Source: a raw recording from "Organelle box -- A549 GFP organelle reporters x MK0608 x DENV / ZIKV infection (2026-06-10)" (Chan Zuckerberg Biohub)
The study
Live A549 human lung adenocarcinoma cells carrying a GFP organelle marker and an mCherry virus reporter were filmed with or without dengue or Zika virus, in DMSO (vehicle) or MK-0608, an inhibitor of viral genome replication.

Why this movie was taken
It is one of 9 fields of the uninfected, 30 uM MK-0608 condition (well 04), a drug-only control to compare with uninfected DMSO and with Zika-infected wells. Top left: GFP-TOMM20 (mitochondrial outer membrane), maximum projection that may not span the whole cell depth. Top right: label-free phase, one plane. Bottom left: mCherry pAL17, a Zika translocation sensor; from general knowledge, such sensors are anchored in the endoplasmic reticulum and move into the nucleus when the viral protease cuts them. Bottom right: merge, GFP green, mCherry magenta. Spinning-disk confocal, 0.352 µm per pixel; 4 frames at 0, 6, 12 and 18 h after the first frame. Cells can move, divide or detach unseen between frames. Display contrast is fixed, gamma 0.7; the brightest parts can saturate. Bleaching, drift and focus are uncorrected. Fields of one well may overlap.

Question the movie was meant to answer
In uninfected cells given MK-0608, do the mitochondrial network, the sensor's location and brightness, and the cells' number and shape change over 18 h, and if so how?

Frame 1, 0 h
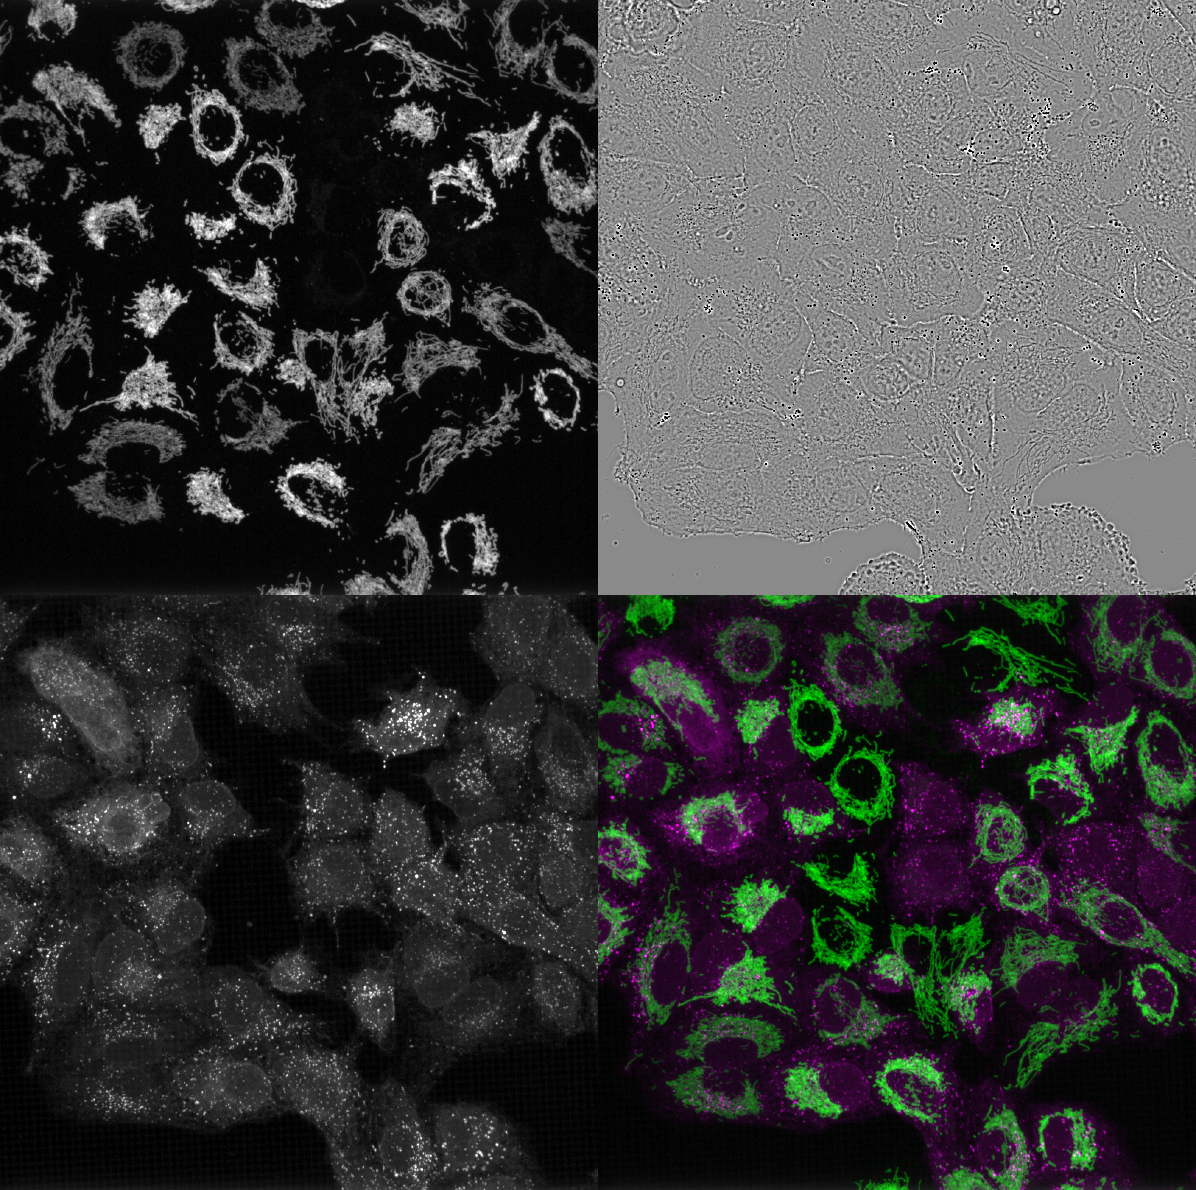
These A549 cells are epithelial-like lung carcinoma cells that spread as a flat sheet, and phase shows a nearly continuous one whose free margin faces bare substrate over about 7% of the field. GFP-TOMM20 marks the mitochondrial outer membrane, where fusion, fission and microtubule transport set network shape. The pAL17 sensor should stay on the ER unless a viral protease releases it to the nucleus; with no virus, any nuclear signal is background. MK-0608 (7-deaza-2'-C-methyladenosine) is a nucleoside analogue aimed at the viral polymerase. A close relative, 2'-C-methyl-ATP, is a poor but chain-terminating substrate for human mitochondrial RNA polymerase in vitro (PMC3499576), so mitochondria are a sensible place to look for off-target harm.

Most cells look spread and healthy, though one sensor-free cell at the upper left corner is raised and lumpy and two at the lower margin have beaded, blebby edges. Mitochondria ring the nucleus or gather on one side, as long separate tubules in some cells and as dense, shorter elements in others, so this variety is the baseline. TOMM20 brightness differs between neighbours and is almost absent in several sensor-carrying cells, while some TOMM20-bright cells lack visible sensor; expression is therefore mixed. The sensor forms a diffuse haze with many bright puncta, probably mCherry accumulated in lysosomes or aggregates. It also outlines nuclei, as ER continuous with the nuclear envelope would, and shows one puncta-rich cell on the left whose nucleus already carries small side lobes. Several nuclei are about as bright as their cytoplasm, but none is strongly filled, so later frames must be judged against this faint nuclear background.

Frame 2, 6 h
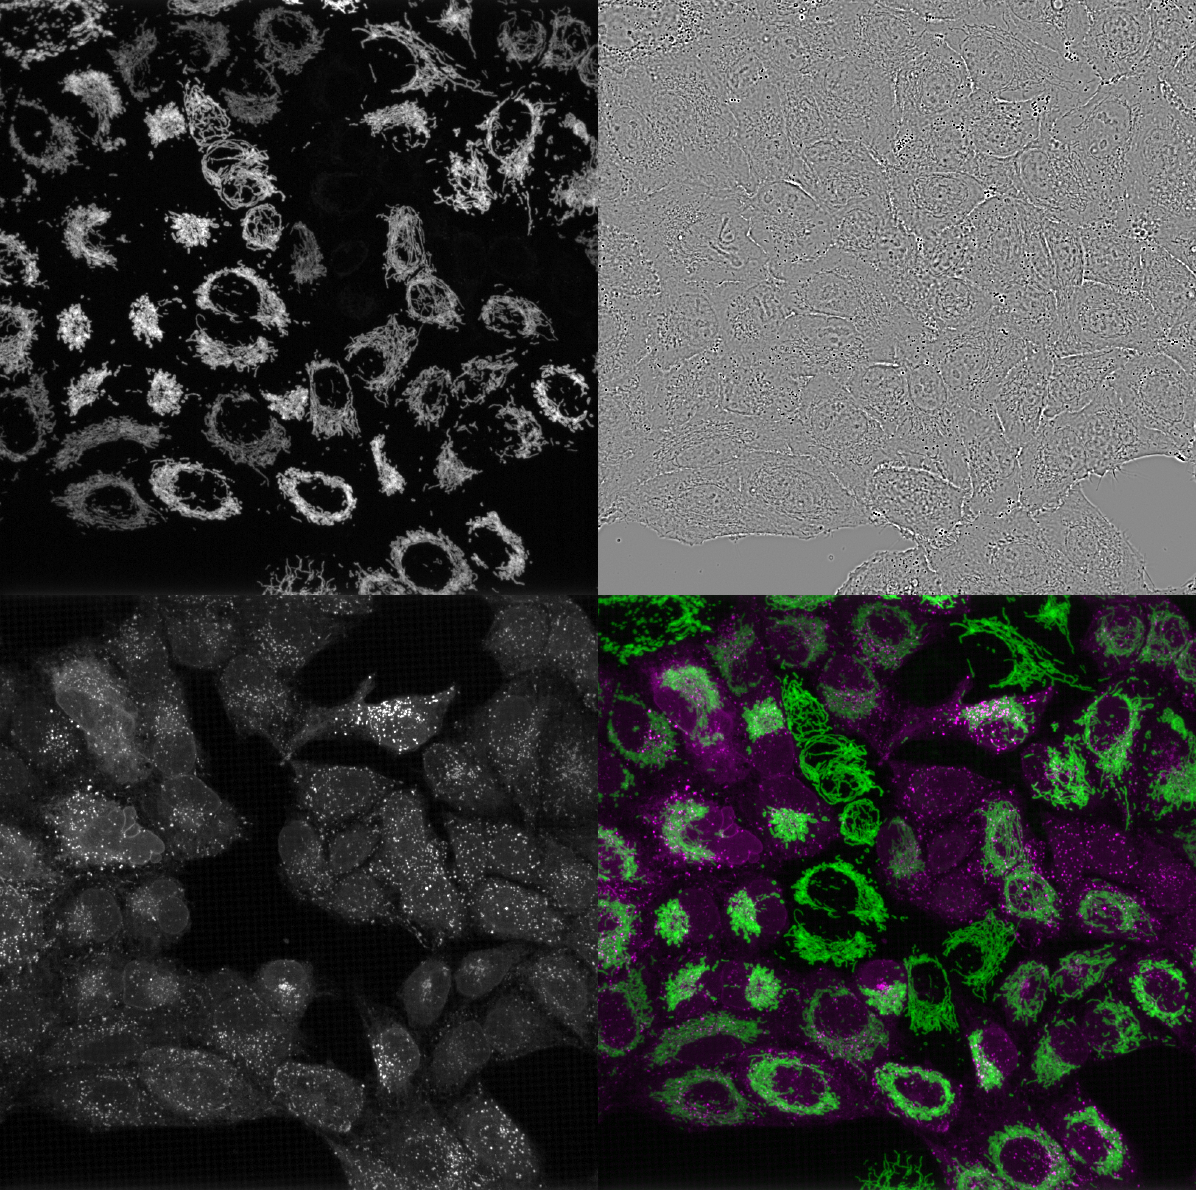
The sheet stays alive and motile under MK-0608: cells have crawled and reshaped, and at the free margin they have spread over bare substrate, shrinking both the lower-left and lower-right patches by roughly a sixth to a quarter. The blebby edge cell at the lower right has spread into a smooth one. The cell with the densest sensor puncta has elongated and now has a long, thin process, as a migrating cell would. Where one of two neighbouring TOMM20-poor cells lay, there is now a tight group of smaller ones. Two of these are also TOMM20-poor and are probably daughters of a division missed in the 6 h gap; another clearly carries TOMM20, so it more likely crawled in. Division and migration are therefore both rearranging this group.

Mitochondria are redistributed with their cells and, with one exception, not collapsed into fragments. Several sensor-poor cells have long, looping tubules, while others keep compact clusters of short elements, both within the starting variety. The exception is the sensor-free corner cell that was raised and lumpy: it is now broad, with a granular border and scattered, separate short mitochondria. It may be respreading after division or may be stressed; a single cell at the field edge cannot say which. Elsewhere this argues against strong early mitochondrial harm, though respiration is not measured. The sensor remains haze plus puncta, and its envelope signal now shows the puncta-rich cell on the left with a deeply lobed, folded nucleus, seen in phase too. No nucleus is strongly filled, as expected without viral protease.

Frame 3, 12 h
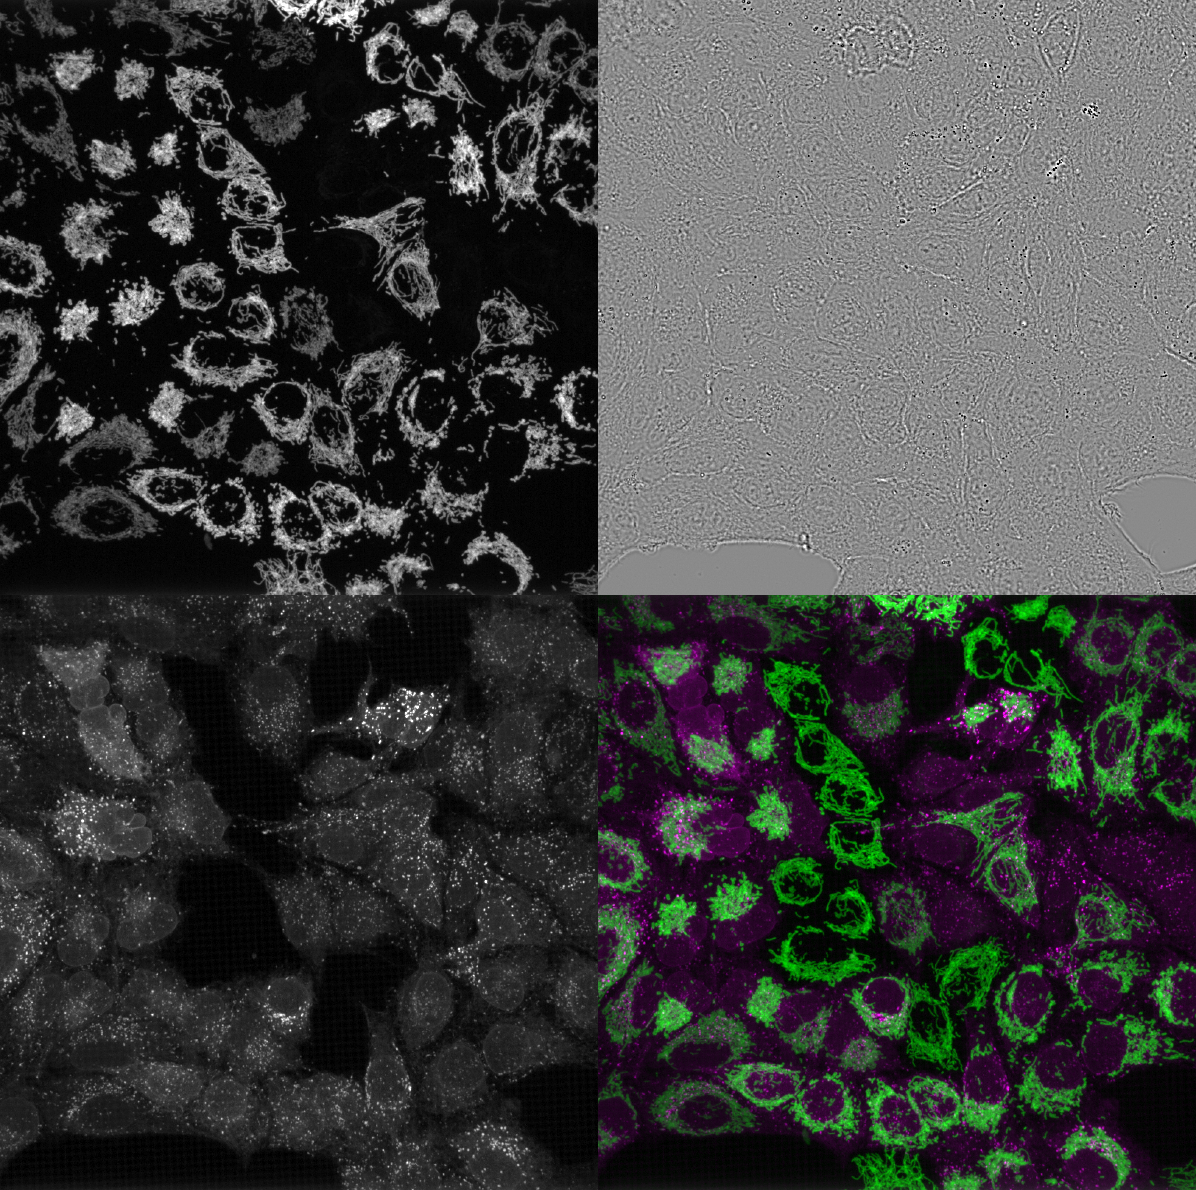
The uninfected sheet keeps growing and closing its gaps under MK-0608, and one cell appears to be caught dividing. Near the top edge, the upper of two TOMM20-dim neighbours, a flat cell with a ring-like network at 6 h, is now a raised, two-lobed body with its mitochondria dispersed as short pieces through both lobes. That is what a cell in late mitosis or cytokinesis should look like, since mitochondria in other cells fragment at mitosis and re-elongate as cytokinesis ends (PMC8595210). A blebbing or dying cell could look similar in phase, where focus is poor here. The bare patches at the lower margin have each shrunk by about 40% as cells spread into them. Where two TOMM20-bright cells lay along that margin there are now four smaller ones, and the cell with the brightest sensor haze has been replaced by two adjacent cells of similar brightness, their lobed nuclei facing each other. These matched pairs strengthen the case for further divisions missed between frames. The sensor-free corner cell with scattered mitochondria is no longer in the field; it may have moved out or been lost.

The mitochondrial network persists in the spread cells. One triangular cell draws long tubules out along its process, while the smaller paired cells along the margin hold short elements much like those at the edges of the two cells they replaced, so a new drug effect is not needed to explain them.

The sensor remains cytoplasmic haze plus puncta without strong nuclear filling.

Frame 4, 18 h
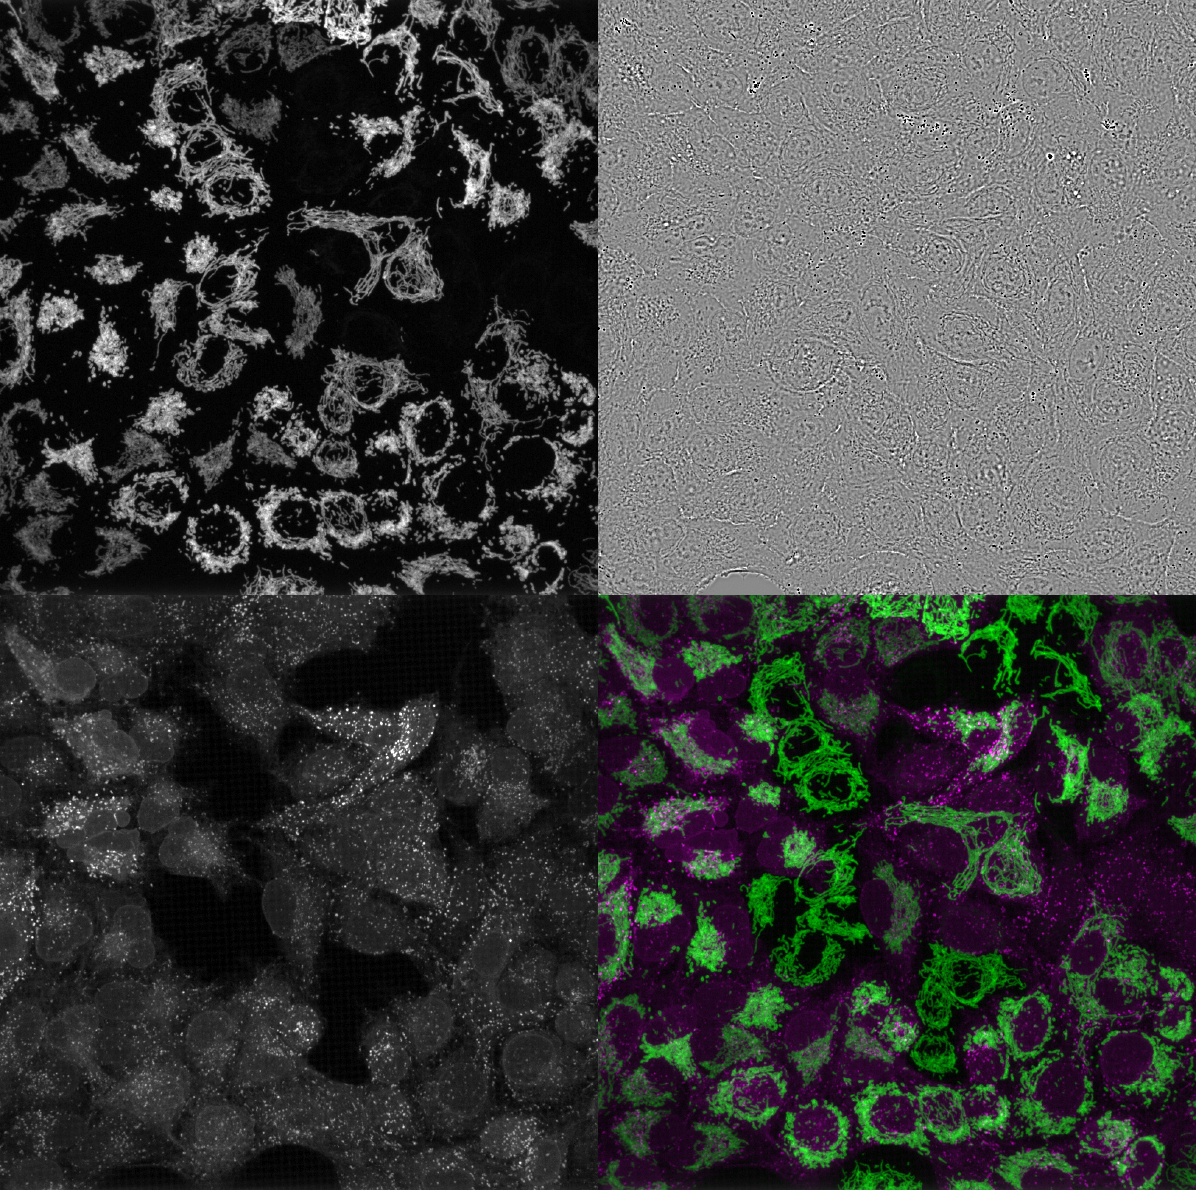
The uninfected cells have nearly closed the sheet after 18 h in MK-0608: the bare patch at the lower right is gone and only one small sliver remains along the lower margin. Spreading and division filled it. The two-lobed cell seen near the top edge at 12 h has given way to two flat cells of matching dim TOMM20, each with a reticular network. The cell therefore most likely divided rather than died, and its short mitochondria were probably a passing mitotic state. The puncta-rich cell at the left has likewise given way to two adjacent puncta-bearing cells, as if a division had shared its deposits, and its nuclear lobing persists in this pair.

The triangular cell has drawn its mitochondria into long parallel bundles along two arms, probably on microtubules. Sensor-poor neighbours also keep long tubules, while some lower cells have rings of short elements. Uninfected vehicle-treated cells at the same time also mix long tubules, compact clusters and shorter elements, so cell state or reporter expression is a likelier cause than the drug, though a small effect on respiration would not show here.

The sensor stays as haze and puncta. Many nuclei are outlined by the envelope and about as bright as their cytoplasm, but none is strongly filled as nuclei are in untreated Zika-infected cells, so there is no clear release signal.

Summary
A549 cells spread as an adherent sheet, position mitochondria by transport and remodel them by fusion and fission. At 0 h the sheet had a free margin, with about 7% of the field bare, and its mitochondria ranged from long tubules to dense perinuclear clusters. By 6 h cells had moved and spread over bare substrate, and a tight group of smaller cells suggested both a missed division and migration. At 12 h matched neighbours had replaced single cells, and one TOMM20-dim cell near the top edge was raised and two-lobed with dispersed short mitochondria; at 18 h two flat, equally dim cells lay there with reticular networks, so this was most likely a division caught in progress. By 18 h the sheet was nearly closed and crowded. Migration into and out of the field also contributed: one sensor-free corner cell with scattered mitochondria at 6 h was gone by 12 h.

Mitochondria kept a connected, varied organisation throughout: one triangular cell drew tubules into long bundles by 18 h, while several lower cells held rings of short elements. The pAL17 sensor remained haze plus puncta, without strong nuclear filling, as expected when no viral protease is present. Nothing here shows widespread death under MK-0608.

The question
Largely answered at the level of shape. Mitochondrial networks persist and move with their cells. A simple score of free tubule ends per network length barely changes over 18 h here (9.7 to 10.2 per 100 pixels), as in two further drug fields and two uninfected DMSO fields (10.1-10.3 to 10.5-10.7), whereas it rises in a Zika-infected DMSO field (10.3 to 12.1). The drug therefore causes no visible fragmentation, though respiration is unmeasured. The sensor stays outside strongly filled nuclei; its typical haze is steady, while its brightest puncta dim by about 16%, as they also do in DMSO, so bleaching or dilution by growth could explain it. Cell number rises, by rough eye count from about 55 to more than 80, and many cells become smaller as gaps close. DMSO fields close their gaps as well, so no strong growth block is seen, but few fields from one well per condition cannot exclude mild slowing, and six-hour gaps hide divisions and losses.

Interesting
1. Sensor-free, TOMM20-bright cells in the central patch keep long, looping tubules, whereas many sensor-carrying cells have compact clusters. Sensor load on the ER might alter ER-mitochondria contacts, or these cells may be a clone. The second is likelier: regions with little sensor do not have longer tubules in the two other drug fields, and here the triangular cell carries sensor yet has long bundles. Sorting cells by mCherry level and measuring tubule length cell by cell would test it.

2. The puncta-rich cell on the left has small nuclear lobes at 0 h and a deeply folded, lobed nucleus at 6 and 12 h, and both puncta-bearing cells there at 18 h are lobed. The sensor-bright pair nearby is lobed too. This could be faulty chromosome segregation inherited through division, or overlapping nuclei. The lobing is clear in the envelope signal and preceded the first frame; its cause is unknown. A DNA dye, z-stacks and ten-minute imaging would tell.

3. Very bright puncta persist in the densest upper-right cell or its progeny, while neighbours have few. Red fluorescent proteins cut from their fusions are known to be stable in lysosomes and accumulate there (shown in C. elegans, PMC10085801), and such deposits could be inherited. Persistence is clear, identity unknown; LysoTracker or LAMP1 colocalisation and lineage tracking would test this.

